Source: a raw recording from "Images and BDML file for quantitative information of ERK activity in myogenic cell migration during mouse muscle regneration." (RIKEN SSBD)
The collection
Hindlimb muscle of live mice was injured with cardiotoxin and imaged by two-photon microscopy, with EKAREV-NLS (ERK biosensor) or Fucci (cell-cycle) reporters in Pax7-lineage cells. At 3 days after injury, mice were also imaged before and after DMSO, a MEK inhibitor or a CDK inhibitor.

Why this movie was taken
It is one recording of many, from day 0 of the time course, inferred to be before injury, with no drug. The mouse is R26R-EKAREV/Pax7-CreERT2. Green: nuclei of Pax7-lineage cells (satellite cells and progeny); CFP and FRET are summed, so brightness does not report ERK activity. Magenta: tdKeima in non-recombined cells, mainly myofibres. Channel identities are inferred, and both colours can include autofluorescence and bleed-through. Excitation 840 nm; 13 frames about 5 min apart, 0 to 60 min, excerpted from a longer session; 0.795 µm per pixel. Each frame projects a 50 µm stack (green maximum, magenta mean), so depth is lost. Files join at frames 5 and 10, where focus and brightness can step. Sideways drift was corrected; depth drift and tissue deformation remain, so nuclei can fade, appear or shift together. The brightest objects may saturate.

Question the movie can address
What do the positions and shapes of green nuclei do over an hour in muscle at day 0?

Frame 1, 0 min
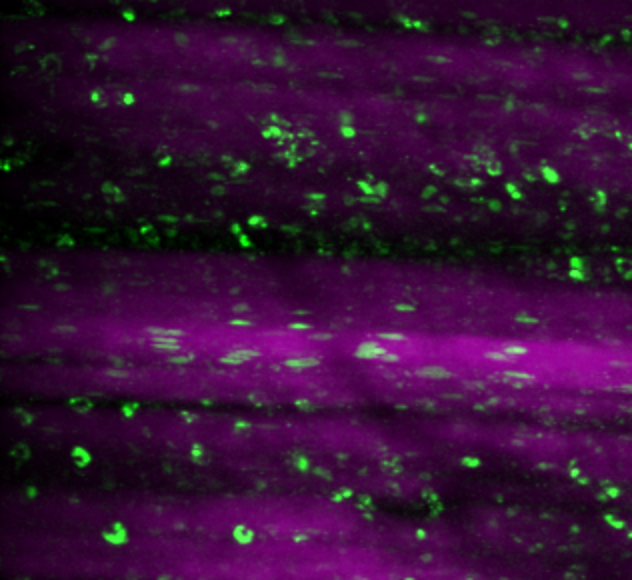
This is living hindlimb muscle, inferred to be uninjured: long, multinucleated myofibres run in parallel, carrying tdKeima, separated by dark seams of connective tissue and probably vessels. In resting muscle generally, Pax7-positive satellite cells lie quiescent between each fibre's membrane and basal lamina; cardiotoxin damage makes them activate, migrate, divide and fuse. ERK activity during that migration is the collection's subject, but here the summed reporter shows only nuclear position and shape, so the hour gives a baseline for motility.

The tissue looks intact, with continuous fibres and many smooth, slender nuclei lying along the fibre axis, as expected for nuclei confined against or inside a fibre. Some form evenly stacked groups on the fibre richest in tdKeima, which may be true neighbours or one nucleus recorded repeatedly as the fibre moved. Even counting each group once, about fifteen nuclei lie along the half millimetre in view. A mouse EDL fibre carries only about six satellite cells over 5 mm, but about five myonuclei per 100 µm [PMC2836990]. Many here are therefore probably myonuclei: a recombined cell that fused could supply NLS-tagged reporter that neighbouring nuclei import.

A second population looks different: bright granular clumps, rings and C-shapes, many along the seams. Their signal surrounds a dark centre, the reverse of a nuclear reporter, so I suspect autofluorescent, granule-filled interstitial cells such as macrophages. Depth is collapsed, so those over fibres may lie above them. One frame cannot show whether either population moves.

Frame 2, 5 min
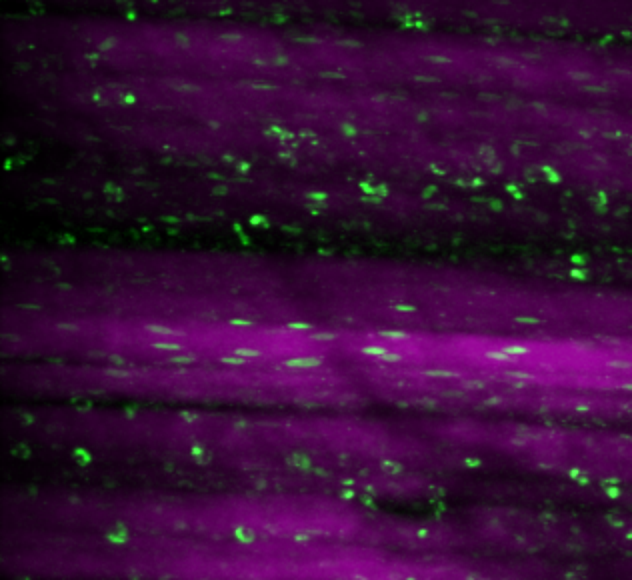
The slender nuclei stay in place along their fibres over these 5 minutes, as expected of satellite cells held under the basal lamina or of myonuclei anchored in a fibre. What changes is their apparent number: the stacks of three or so parallel nuclei on the tdKeima-rich fibre now resolve into one or two clean, tapered nuclei at the same sites, while their neighbours barely shift.

Nuclei cannot plausibly vanish or fuse at several sites at once, so the fibre probably moved while the first stack was being collected, printing the same nuclei repeatedly in the projection. The cleaner view still leaves about fifteen nuclei on this fibre, so the case for myonuclear labelling does not depend on the stacks.

The granular cells keep their places too, but many dim across the whole field: rings and C-shapes over the fibres lose about a third of their signal, while the brightest nuclei at the edge of the tdKeima-rich fibre keep theirs. Dimming in place at so many sites suggests a layer of these cells is leaving the imaged depth, rather than cells crawling away or rearranging their granules.

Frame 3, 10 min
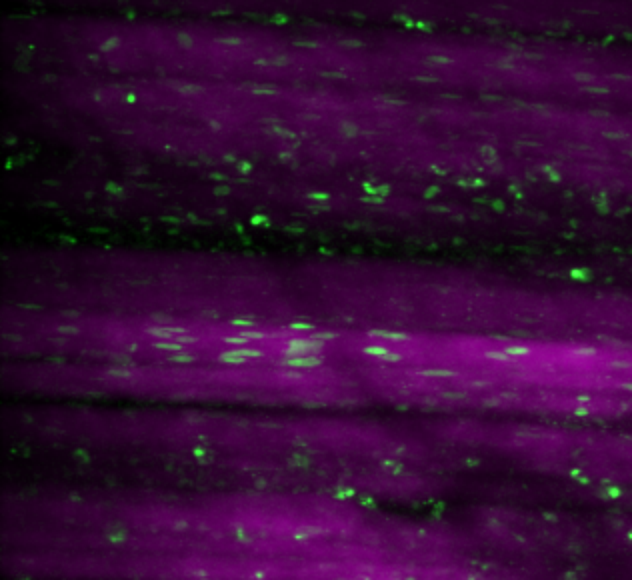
Most slender nuclei hold their positions and stay aligned with their fibres, so the myogenic nuclei still show no migration at 10 minutes. The muscle itself is what moves. One nucleus on the tdKeima-rich fibre is drawn out sideways into a block and others gain parallel copies, probably because a contraction or a breath displaced the fibre during the stack.

Several granular clumps over the fibres dim further without moving away. Two slender nuclei just outside the tdKeima-rich fibre, and one along its flank, fade almost completely in the same interval, leaving only faint traces at their own sites, while most nuclei on that fibre stay bright. Simultaneous loss of both kinds of object, without any visible departure, fits a shallow layer leaving the imaged depth better than crawling cells. It supports my guess that these granular cells lie above the fibres, and suggests that a few myogenic nuclei are shallow too.

The paired granular bodies in the seam are now one, more likely a lost duplicate than two cells merging.

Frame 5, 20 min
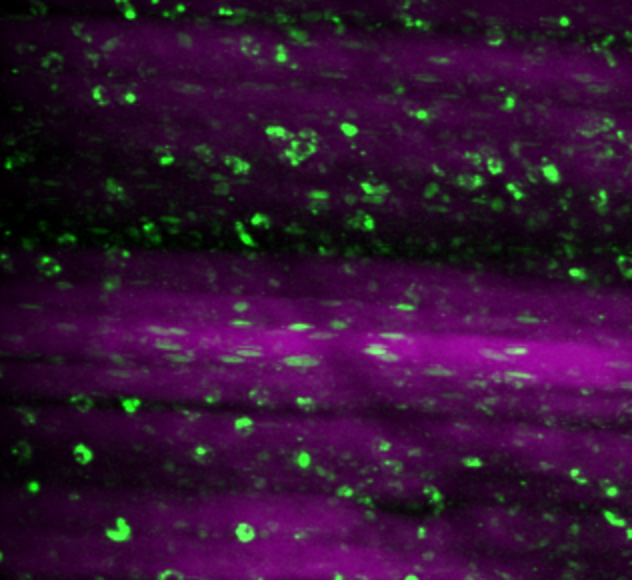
The muscle shows no sign of mobilising its myogenic cells by 20 minutes: on the tdKeima-rich fibre, the slender nuclei sit where they were, still aligned with the fibre axis. Parallel copies at 15 minutes, about 5 µm from their originals and on the same side, have mostly collapsed to single nuclei, so the fibre probably lay stiller during this stack.

The granular cells suddenly seem far more numerous, but this is probably not an influx. They brighten across the whole field within one interval, at the file join where focus can step, and several bright rings and C-shapes replace dim clumps already at those sites. The two slender nuclei just outside the tdKeima-rich fibre, and the one on its flank, also return at exactly their old sites, so they were real nuclei that had left the imaged depth. Meanwhile about half the slender nuclei detectable in the neighbouring fibres fade. The stack therefore now samples a different depth, probably nearer the surface, which strengthens the case for a separate, shallow interstitial layer.

Clearer rings of granules around dark, nucleus-sized centres fit autofluorescent, macrophage-like cells better than a nuclear reporter, though their identity stays a guess.

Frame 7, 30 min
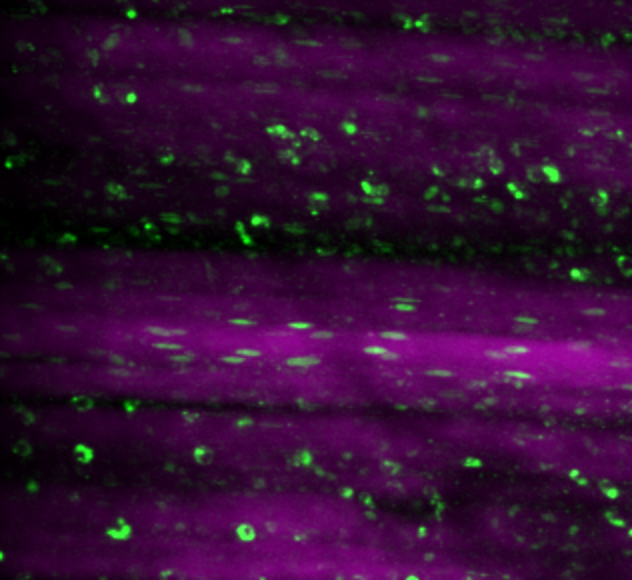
The myogenic nuclei remain in place at 30 minutes: on the tdKeima-rich fibre, the same tapered nuclei keep their spacing and their alignment with the fibre axis, so they are still confined rather than migrating. A thin nucleus newly beside one just outside that fibre is probably a motion copy or a neighbour entering the depth, since it appears abruptly, without a visible approach.

The granular cells are not leaving the tissue. Many dim at their own sites, step by step through 25 and 30 minutes, while more slender nuclei show in the neighbouring fibres. The stack is probably drifting deeper again, reversing the shift at 20 minutes, which supports a mostly superficial interstitial layer. One large granular ring breaks into separate clumps as it dims, more likely parts of it leaving the depth than a cell dividing.

The C-shaped and ring-shaped cells over the fibres farther along stay bright without travelling. If these are macrophages, they look sessile, as resident ones often are in undamaged tissue.

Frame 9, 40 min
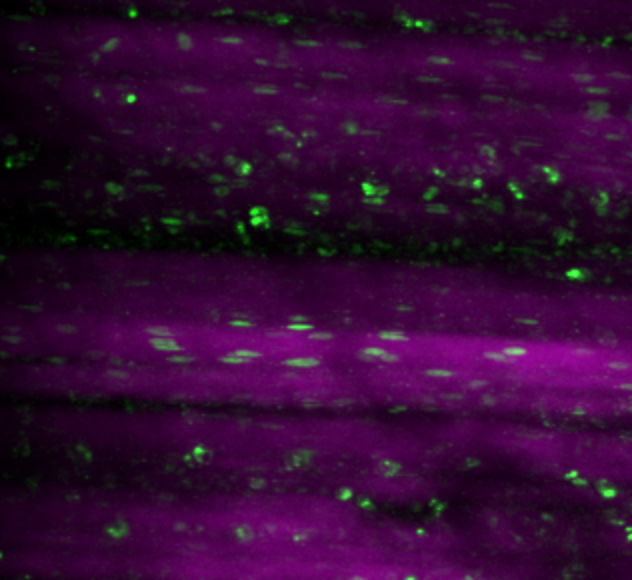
The myogenic nuclei still show no migration at 40 minutes: along the tdKeima-rich fibre most keep their spacing and axial alignment, and others sharpen in place in the neighbouring fibres. One nucleus on that fibre broadens into a stepped block, probably through tissue motion rather than real swelling. The thin nucleus that appeared at 30 minutes was gone by 35, which favours a motion copy.

The granular cells fade at their own sites through both intervals, consistent with the imaged depth continuing to move deeper. The large C-shaped and ring-shaped cells now dim too, so their brightness at 30 minutes did not set them apart. Two slender nuclei just outside that fibre and one on its flank fade with them, so some myogenic nuclei probably lie shallow as well.

One granular cell beside the central seam appears twice at 35 minutes, as two matching arcs about 10 µm apart across the fibre axis, and as a tighter, lobed pair at 40. A slender nucleus nearby doubles toward the same side at 35, and two nuclei along the edge of the tdKeima-rich fibre do so at 40. Tissue motion therefore probably copied this cell; its granules need not have rearranged, and the cell does not travel.

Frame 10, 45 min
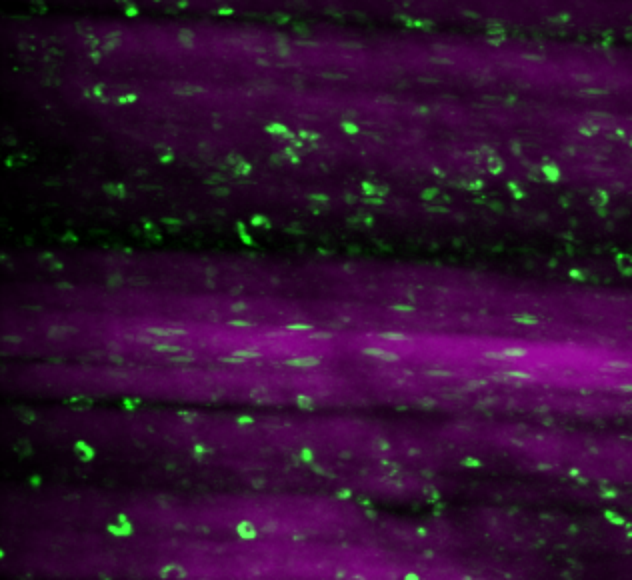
The granular, probably interstitial cells brighten across the whole field within one interval, but this is again unlikely to be an influx. It repeats the 20-minute change at the second file join, so the stack was probably refocused shallower after drifting deep. Several cells that had dimmed return as sharp C-shapes and rings at their old sites, as expected of sessile cells. Others show along the narrow seam with no visible approach. One has a faint tail, either a process or a neighbouring cell.

The myogenic nuclei remain confined, keeping their places and axial alignment on the tdKeima-rich fibre. The stepped block there is a slender nucleus again, so it was distorted by motion, not swollen. Two slender nuclei just outside that fibre brighten in place, supporting a shallow position for some myogenic nuclei.

The lobed cell beside the central seam is compact again, next to a brighter elongated body, so its enlargement was not lasting growth.

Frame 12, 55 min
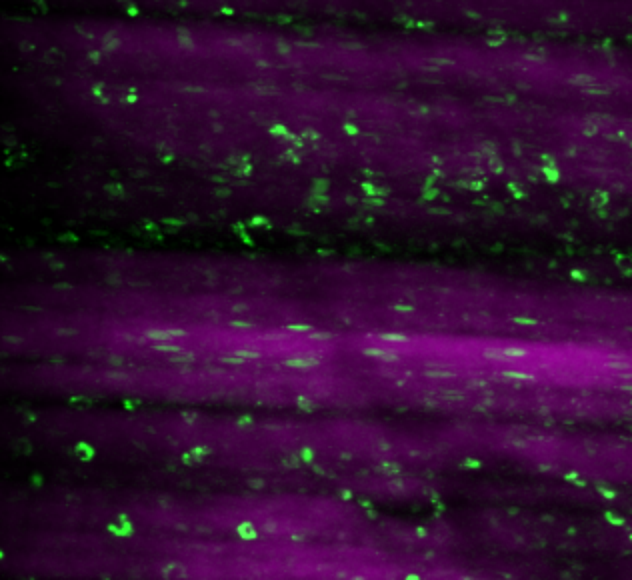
The myogenic nuclei still show no migration at 55 minutes: on the tdKeima-rich fibre the same tapered nuclei keep their spacing and axial alignment, so confinement remains the best reading.

The muscle itself is still twitching or being moved by breathing. At 50 minutes several granular cells beyond that fibre smear or double, while its nuclei stay clean; by 55 most are compact again. At 55, a slender nucleus in the fibres across the central seam becomes a block standing across the fibre axis, and a body farther along stretches the same way. Each movement probably caught only the depths being scanned at that moment, so neither change suggests swelling or crawling.

One granular cell beyond the tdKeima-rich fibre goes from compact to lobed at 50 minutes and keeps a smaller side body at 55. The new lobe lies on the side where neighbouring granular cells smear at 50, so motion probably adds to it. A smaller body was already visible there at 40, when the imaged depth was greater, so a deeper neighbour may also contribute. Spreading granules or a new process are less likely. The sharpest C-shaped and ring-shaped cells hold their sites.

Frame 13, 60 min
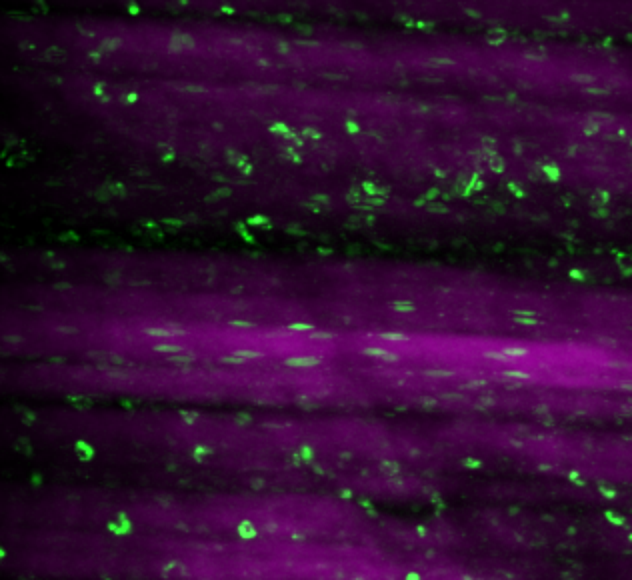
The myogenic nuclei end the hour where they began it: on the tdKeima-rich fibre the same slender nuclei keep their spacing and axial alignment at 60 minutes. This fits quiescent satellite cells held under the basal lamina, or myonuclei, though an hour cannot exclude slower movement.

Tissue motion still explains the apparent changes. Two nuclei just outside that fibre each gain a thin parallel partner on the same side at a similar offset. Two simultaneous divisions are far less likely than one small displacement copying both. Across the central seam, the block is a slender nucleus again, so it had not swollen, and the stretched body farther along resolves into two ovals.

The granular cell that broadened beyond the tdKeima-rich fibre is compact again, so it shows no lasting spread. Another near the central seam gains a bright rod across the fibre axis, perhaps rearranged granules or a motion streak. Most others, probably sessile interstitial cells, keep their sites.

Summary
In resting muscle generally, Pax7-positive satellite cells lie quiescent between a myofibre's membrane and its basal lamina, and migrate only after activation. Here most slender nuclei along the tdKeima-rich fibre kept their spacing and axial alignment from 0 to 60 minutes; those that could be matched cleanly ended within about 2 µm of where they began, as expected of confined satellite cells or anchored myonuclei. The summed reporter says nothing about ERK activity.

The muscle itself moved. Stacked, paired or block-shaped nuclei at 0, 10, 15, 30, 35, 40, 55 and 60 minutes mostly reverted in later frames, so contraction or breathing probably copied or stretched them. A granular cell doubled at 35 and 40 minutes in the same way.

A second population, granular rings and C-shapes, is probably autofluorescent interstitial cells. They dimmed from 5 to 15 minutes, brightened at 20, dimmed through 40 and returned at 45, mostly at their old sites. Three slender nuclei on or just outside the tdKeima-rich fibre faded and returned with them. Both recoveries fall at file joins, so changing depth explains them better than cells leaving and arriving. Many granular cells also ended shifted together by about 2 to 8 µm, largely in steps at those joins, so repositioning is likelier than crawling.

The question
Partly answered. Followable slender nuclei on the tdKeima-rich fibre neither migrated along it nor changed shape lastingly; compare 0, 30, 45 and 60 minutes. The apparent shape changes were transient: the block at 10 minutes and the paired nuclei at 60 minutes fit motion during the stack, and no convincing division was seen. Nuclei in neighbouring fibres came and went with depth, so they are less certain. The movie cannot separate satellite cells from myonuclei one by one, confirm that granular bodies are Pax7-lineage, exclude movement in depth or slower than an hour reveals, or show that injury changes motility without later time points.

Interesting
1. The ring-shaped and C-shaped cells carry granules around a dark centre. They may be resident macrophages with autofluorescent lysosomes. Confidence is moderate that they are not reporter nuclei, low on identity. Test: image reporter-negative mice, check emission spectra, and stain for F4/80 or CD206.

2. The fibre richest in tdKeima also bears about fifteen labelled nuclei in half a millimetre. A mouse EDL fibre has only about six satellite cells over 5 mm, against about five myonuclei per 100 µm [PMC2836990], so many are probably myonuclei. Satellite cells do fuse into uninjured hindlimb fibres [PMC4677447], and one fused cell could supply NLS biosensor that other nuclei import while they keep making tdKeima. Confidence is moderate for myonuclei, low for the route, because nuclei of an overlying fibre would look similar. Test: stain Pax7, PCM1, laminin and dystrophin, and image soon after tamoxifen.

3. Displaced copies of nuclei at 15, 30, 35, 40 and 60 minutes lie about 4 to 7 µm from the originals, across the fibre axis and toward the same side. A repeated one-sided stroke may be breathing rather than irregular twitching. Confidence is high for tissue motion, low for breathing. Test: record respiration and gate the scan to it.

